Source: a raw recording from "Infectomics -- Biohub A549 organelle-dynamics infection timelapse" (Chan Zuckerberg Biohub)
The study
Live A549 human lung adenocarcinoma cells carrying fluorescent reporters are imaged in 3D over time on Mantis, a combined label-free and light-sheet microscope, under three conditions: uninfected, dengue virus (MOI 5) and Zika virus (MOI 5), with 81 fields each for this marker.

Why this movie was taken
It is one of many fields of the dengue well (B3), collected to record cell and organelle dynamics during infection; it was not chosen for what it shows. Left panel: fluorescence, green = CAAX-mScarlet (plasma membrane), magenta = H2B-IFP (nucleus). Right panel: label-free phase of the same field, one plane. 11 frames, 120 min apart, from 5 h to 25 h after infection (taking the archive's 'hours post perturbation' as the first frame); 0.260 µm per pixel. The fluorescence is a projection that may not span the whole cell depth, shown with gamma 0.7 and fixed contrast; the brightest parts can saturate. No correction for bleaching, drift or focus was added. No channel reports which cells are infected, and fields of one well can overlap, so they are not independent replicates.

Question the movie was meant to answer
How do the shape, membrane, nuclei, position and number of cells in a dengue-exposed well behave over this period, and does anything differ from the uninfected wells?

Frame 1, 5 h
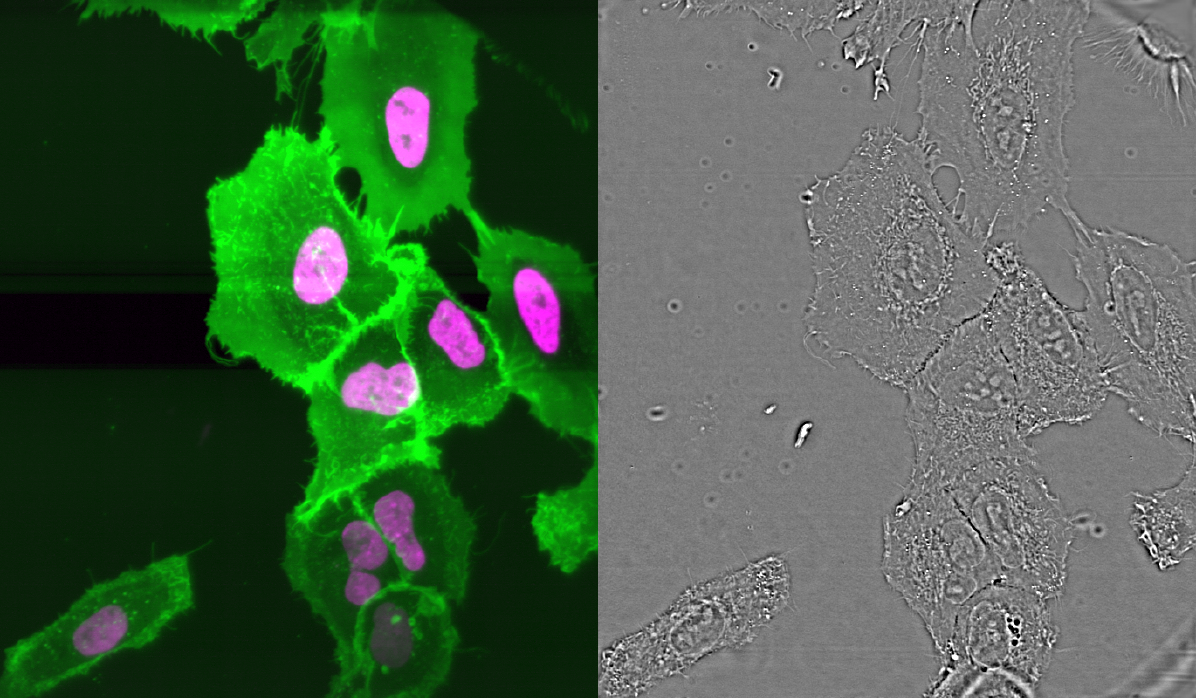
These are A549 cells, flat lung-carcinoma epithelial cells that crawl, divide and form loose contacts with one another. CAAX-mScarlet is anchored by a lipid tail to the inner face of the plasma membrane, so it reports edges, protrusions, contacts and some internalised membrane; H2B-IFP reports chromatin. In other work, dengue enters by endocytosis and replicates on remodelled ER, with new virus generally released from about half a day onward. The movie asks whether shape, adhesion, division or survival change over that period, but nothing here marks which cells are infected.

At 5 h the cells are mostly well spread and adherent, in a sparse island with free space to move into. Short spikes and ruffles fringe their free edges, thin strands link some neighbours, and CAAX is brightest where membranes meet, overlap or fold. The nuclei shown are in interphase, with smooth outlines and H2B-poor nucleoli in most. Some are lobed. Low in the island a CAAX border separates two adjoining cells: one holds two unequal, closely apposed nuclear bodies, the other a single waisted nucleus. Such irregularity is common in this aneuploid line and is not evidence of infection. The small cell at the island's lower end has faint H2B, CAAX-positive internal spots and dense granules in phase, so it may be stressed. Overall, I see no widespread cytopathic effect.

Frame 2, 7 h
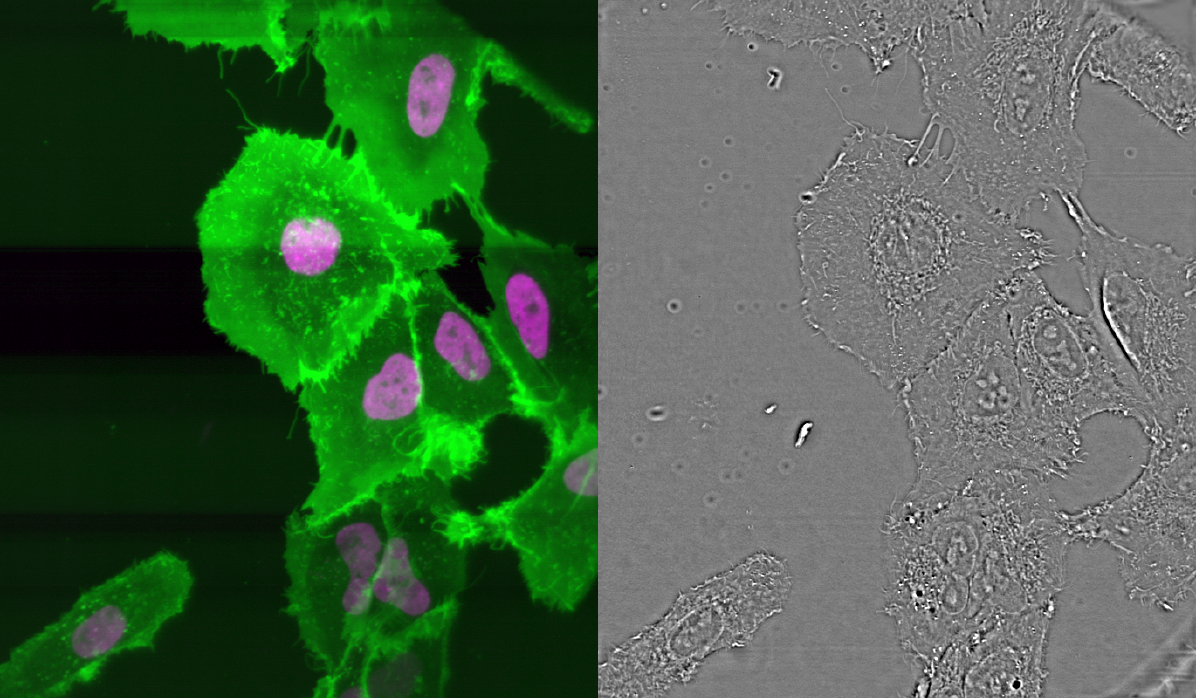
The cells are crawling and remodelling their contacts, so the cytoskeleton and adhesions still look fully active. The large cell at the island's free margin has rounded its outline while pushing a spiky lobe across its neighbours into the adjacent gap, probably by actin-driven protrusion. Its nucleus has gone from an elongated oval to a smaller, rounder profile, and phase granules ring it more tightly. A shift in tension or cell height could explain this; early preparation for mitosis is possible, but I see no condensed chromosomes.

The cell across the lower gap has advanced, bringing its nucleus into view and meeting the lower island with a ruffled edge. Facing it, the central cells raise a dense tuft of CAAX-rich folds.

In the lower pair, still divided by a CAAX seam, one cell keeps its larger and smaller nuclear bodies in close contact, so they may be lobes of one nucleus; the other cell's nucleus has broadened and is lobed too. The small granular cell has probably shifted downward, partly out of view. I see no division or death, and nothing distinctly viral.

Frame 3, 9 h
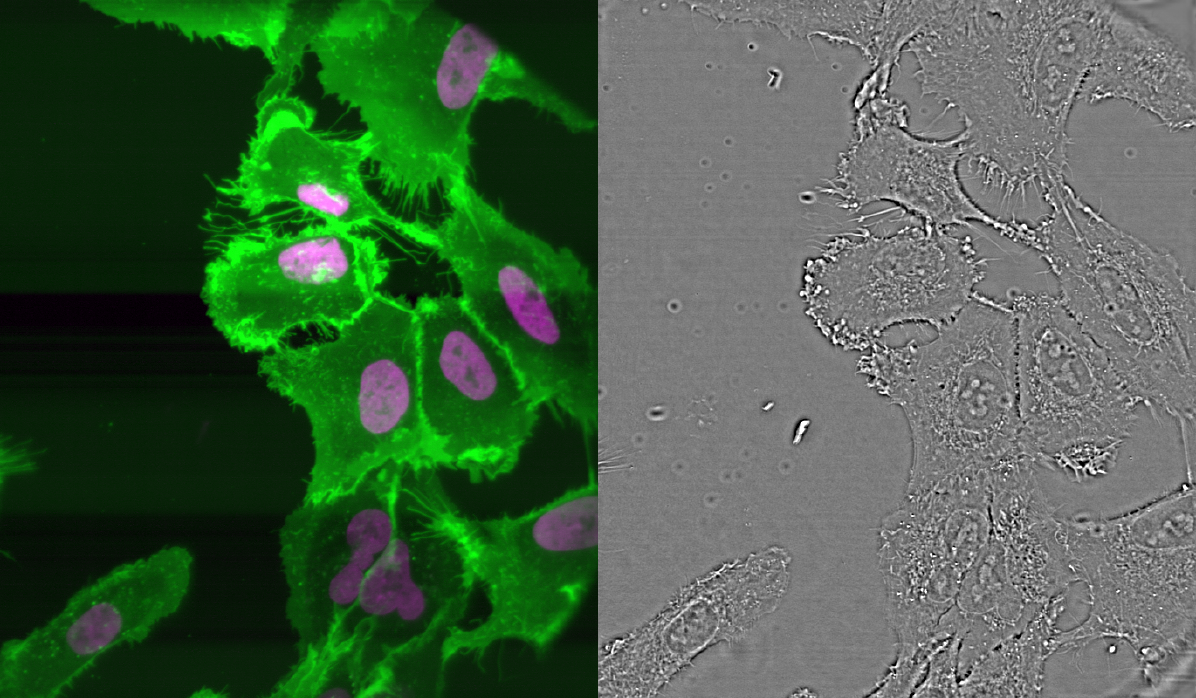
The large cell at the island's margin has very probably divided since the last frame: two smaller cells now occupy its place, each with one H2B-bright nucleus. Both nuclei are elongated roughly parallel to the gap between them, as expected when two separated chromosome sets re-form nuclei; the upper one is still compact and bar-like. Mitosis itself fell between frames, but two hours is long enough for it, and the rounder nucleus at 7 h now fits preparation for division better.

The daughters appear to be respreading. CAAX-rich ruffles crowd their edges, and long parallel strands beside the gap are probably retraction fibres left on the former footprint. The neighbour above has lost its broad contact there and shows a spiky edge.

The central pair's membrane tuft has largely flattened, leaving a straight shared contact. In the lower pair, a narrow H2B waist now links one cell's larger and smaller nuclear bodies, which favours lobes of a single nucleus; the neighbouring cell's lobed nucleus is pressed against it across the CAAX seam. This exposed well still supports division; that cell's infection status is unknown.

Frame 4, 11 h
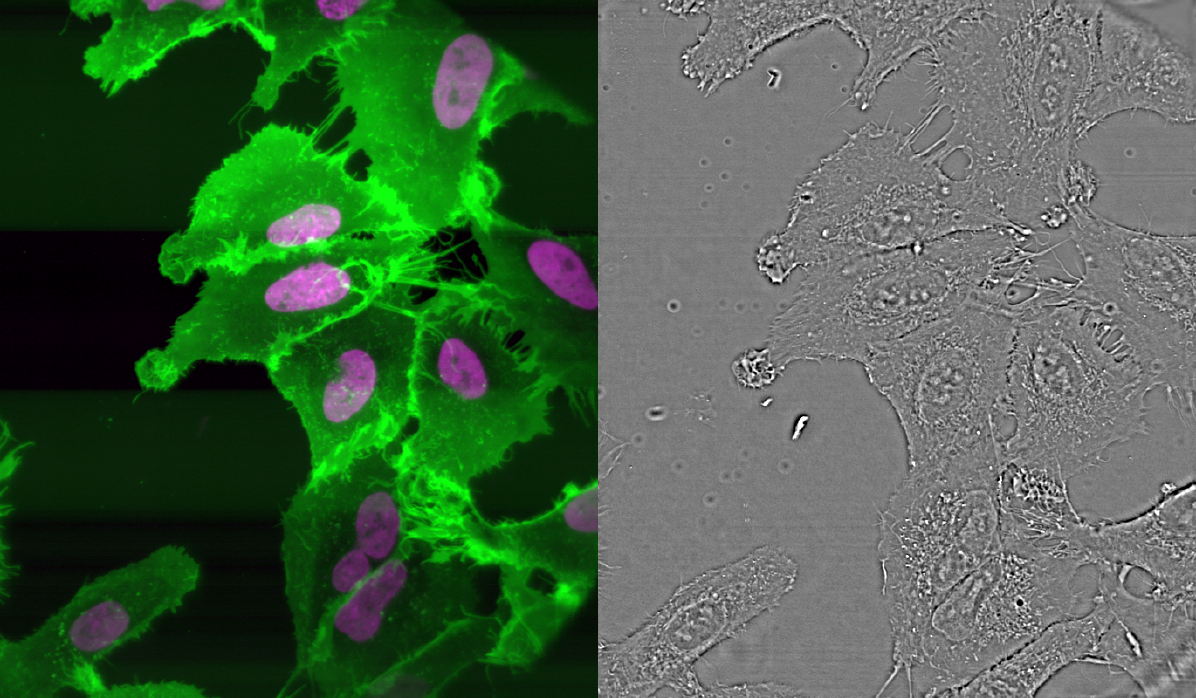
The two presumed daughters have finished returning to interphase, which supports the division reading. The upper nucleus, a compact bar at 9 h, has swollen into a smooth oval like its sister's, and phase shows nucleoli, so chromatin has decondensed and nucleoli have re-formed. Yet a short H2B strand, about 4 µm long, still joins the two nuclei across the shared border, probably a chromatin bridge left by incomplete segregation.

The daughters have flattened and spread until they meet along that border, and the fibres on their free side are gone. Each now pushes an arm ending in a ruffled knob into open space, probably actin-driven exploration. At their inner ends, fine CAAX strands still span the gap, likely tethers drawn out as the cells shifted. The upper daughter has lost its stalk to the cells above but regained contact with the large neighbour beside it.

The central cell's nucleus has become notched, perhaps pressed by perinuclear organelles. Below the central pair, their margin and the incoming cell's tangle in a dense CAAX-rich tuft. In the lower pair, phase and CAAX both show the border between the two cells, one of which still has a large and a small nuclear body. I see no death or detachment.

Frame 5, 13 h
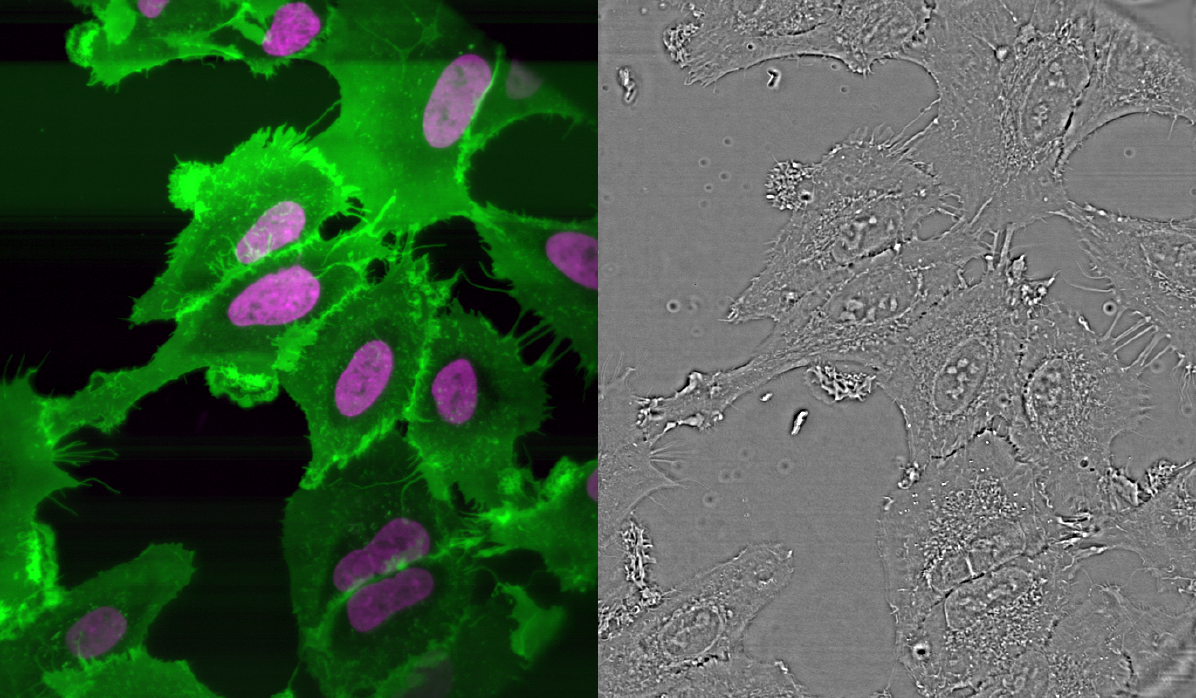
The daughters are polarising and moving outward into the open space. The lower one has grown its arm into a long, ruffle-tipped process that reaches the cell entering across the gap, probably making first contact, while a new fan of CAAX-rich ruffles rises on its flank. The upper one has lost its earlier knob, drawn out a pointed end, and ruffles at a different site, so these protrusions are exploratory and short-lived. Both nuclei have shifted and tilted along with the cells, and the H2B strand between them has held, bending with the move, as a flexible chromatin bridge would. Most CAAX tethers at their inner ends are gone, probably snapped or retracted, and the gap there has widened.

The central cell's nuclear notch has smoothed out, so it was a reversible deformation, probably mechanical. The membrane tuft below the central pair has largely dispersed.

In the lower pair, the nuclei now lie parallel on either side of a brighter CAAX border. Dense phase granules cluster beside the upper of these nuclei; they could be endolysosomes or lipid droplets, and are not specific to dengue. I see no new division, rounding or death.

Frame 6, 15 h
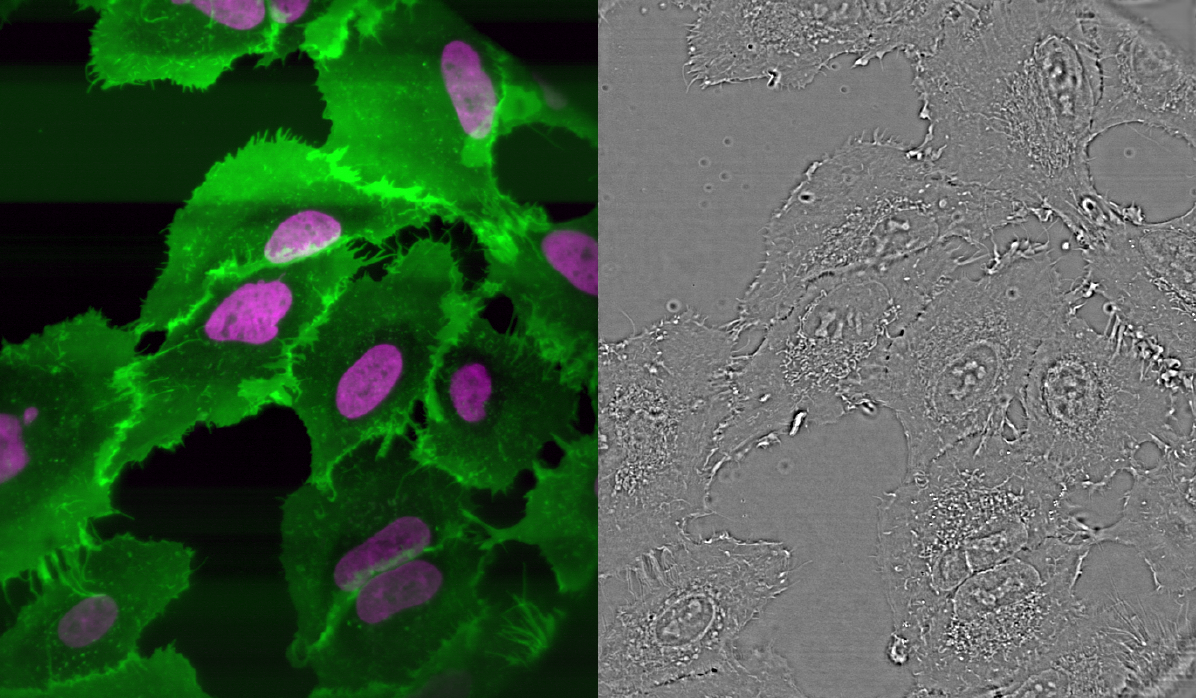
The lower daughter's exploratory process has matured into a broad cell-cell contact. The thin arm of 13 h has filled out into a wide sheet, while the cell across the gap has advanced and brought its nucleus into view. They now meet along a long, CAAX-rich border with interdigitating spikes, which supports the first-contact reading. A small hole of about 35 µm² remains between the two daughters and this cell, so the three are not joined all round.

The upper daughter has resorbed its ruffled knob and pointed end into a broad, short-spiked lamella, and joins the large neighbour along a CAAX-rich seam. The daughters' nuclei have moved in opposite directions along their shared border; only a short H2B stub on the lower one, aimed at its sister, shows of the strand, the rest probably being too thin or out of the projected depth. The lower nucleus is now notched, probably by cytoskeletal forces or the granules packed beside it.

The newcomer's nucleus bears a small H2B bud, perhaps a bleb or micronucleus; these occur in aneuploid lines and do not indicate dengue. The lower pair barely changed. The cells are gaining contacts, without visible rounding or death.

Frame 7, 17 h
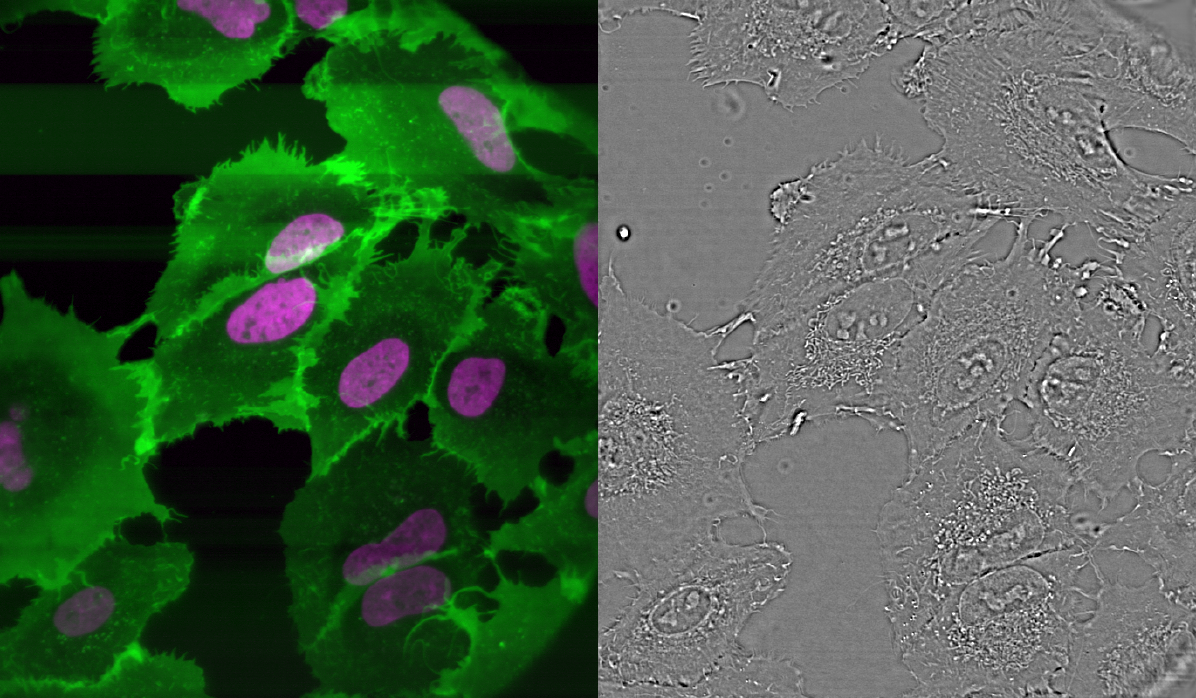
The cells are reworking contacts rather than simply adding them. The long seam between the upper daughter and its large neighbour has shrunk to a bright patch beside a lattice of CAAX-rich strands, probably retraction fibres and bridges left as the two membranes pulled partly apart. The central cell has raised a thin stalk to that junction, dividing the gap there. The newcomer stays joined to the lower daughter, but the hole beside them has about doubled, to roughly 70 µm², so this contact is already loosening at one end.

The lower daughter's nucleus has lost its notch, swung to within about 1.5 µm of its sister's and become a smooth oval; a short H2B stub still lies in the gap, so the bridge has probably only slackened. The central right-hand nucleus has also rounded out, so these dents again look reversible and probably mechanical. The newcomer's H2B body persists, favouring a stable bleb or micronucleus.

At the lower right, a neighbour has spread a broad lamella toward the lower pair, with curled strands at its edge. I see no new division, rounding or death, so no clear cytopathic effect at 17 h.

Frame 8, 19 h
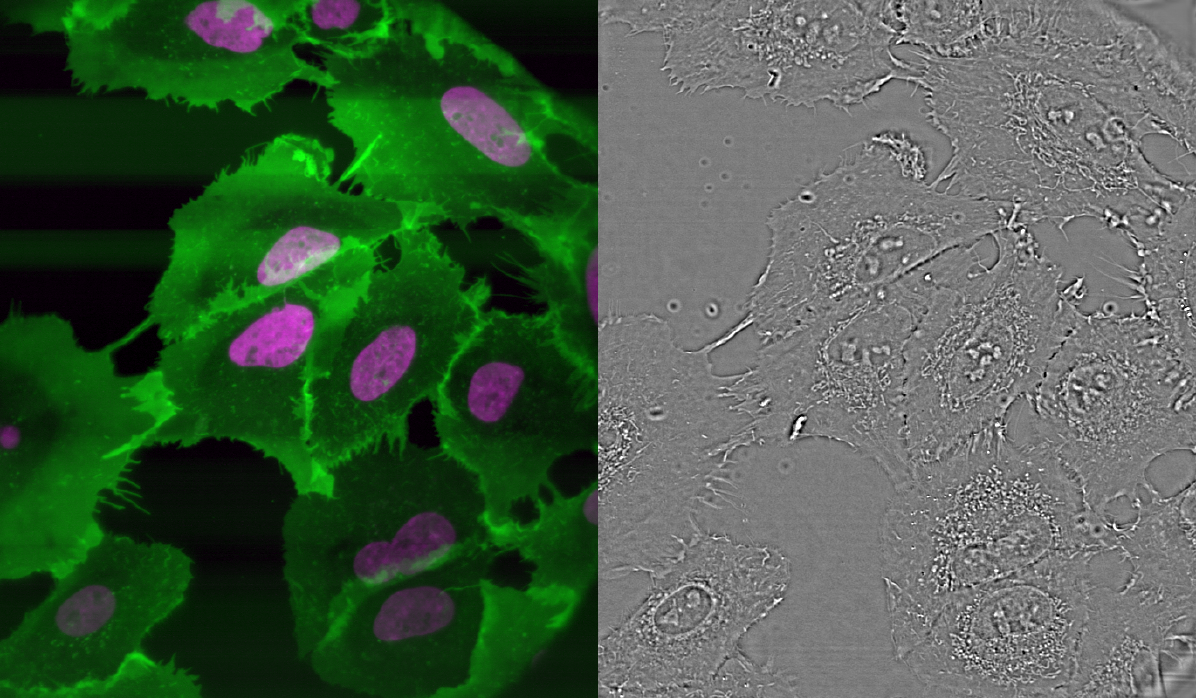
The newcomer is pulling back from the daughters. Its main nucleus has moved out of view, parallel retraction fibres trail from its lower edge, the hole beside the contact has widened to about 120 µm², and the long spiky border has shrunk to a CAAX-rich overlap patch, a taut strand and an upper bridge. Its small H2B body remains visible by itself, which favours a micronucleus, though a hidden link to the main nucleus is possible.

The lower daughter has instead extended a foot along the gap to overlap the lower pair, probably exchanging one contact for another. The upper daughter has cleared most of the strand lattice and raised a ruffled fan beside its large neighbour, keeping a narrow junction at its tip.

The H2B strand between the sister nuclei is plain again now that they have moved apart: it runs from a small bud on the lower nucleus to the upper one, with no membrane strand along it. At least ten hours after division this is very probably a persisting chromatin bridge.

Phase granules still ring the lower pair's nuclei densely, much as at 17 h, and these nuclei remain in interphase. I see no rounding or death.

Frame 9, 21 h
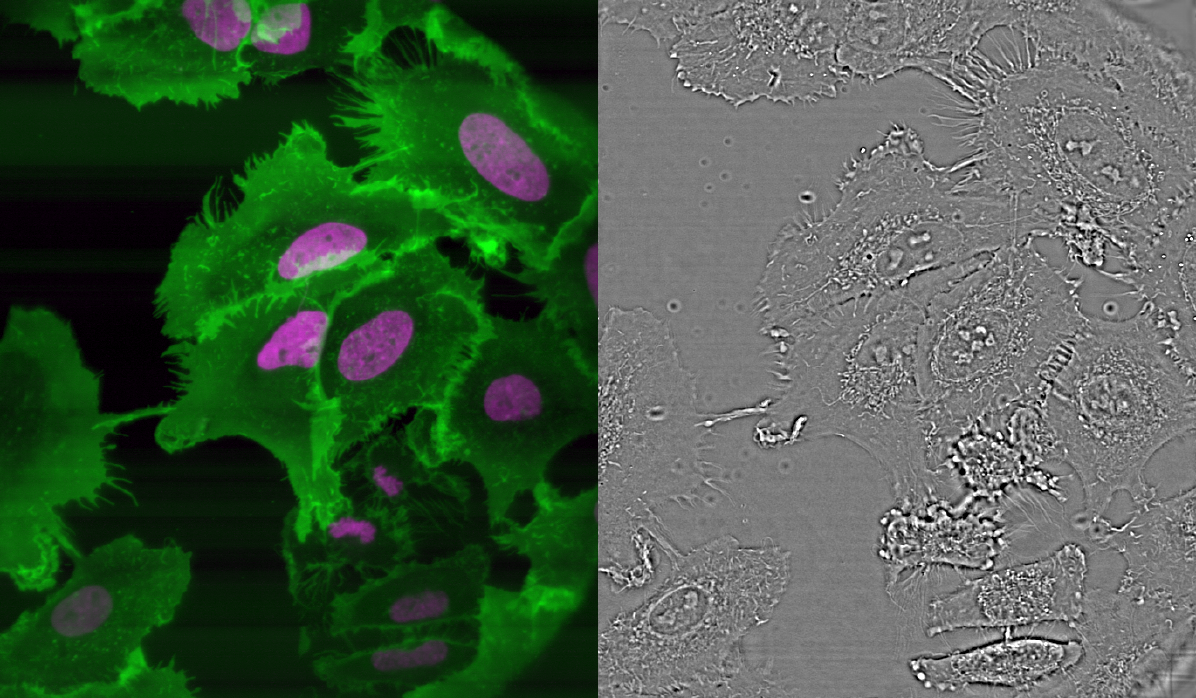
The two adjoining lower cells have very probably both divided since 19 h, leaving four small cells in two pairs where two broad ones lay. Near-synchronous division would suit sister cells, though their ancestry is unseen. The upper pair looks newly separated: its H2B bodies are compact bars, and phase shows crumpled, ruffled margins with fine retraction fibres on the former footprint. The mother's two unequal nuclear bodies have thus been replaced by one compact mass per daughter, so the odd nucleus did not prevent mitosis. The lower pair looks a little further on, with broader, paler nuclei and smoother cells joined by a short phase bridge, probably a midbody. Paired nuclei argue against apoptotic fragmentation.

The thread between the older daughters' nuclei has lengthened to about 9 µm as the nuclei drew apart, as expected of a chromatin bridge being stretched. The lower nucleus is now flattened against the central cell's border.

The newcomer has withdrawn to a thin tether. The large upper neighbour has pulled back, leaving retraction fibres, while regaining a CAAX-rich seam with the upper daughter. Division therefore continues at 21 h in this exposed well, though infection remains unmarked.

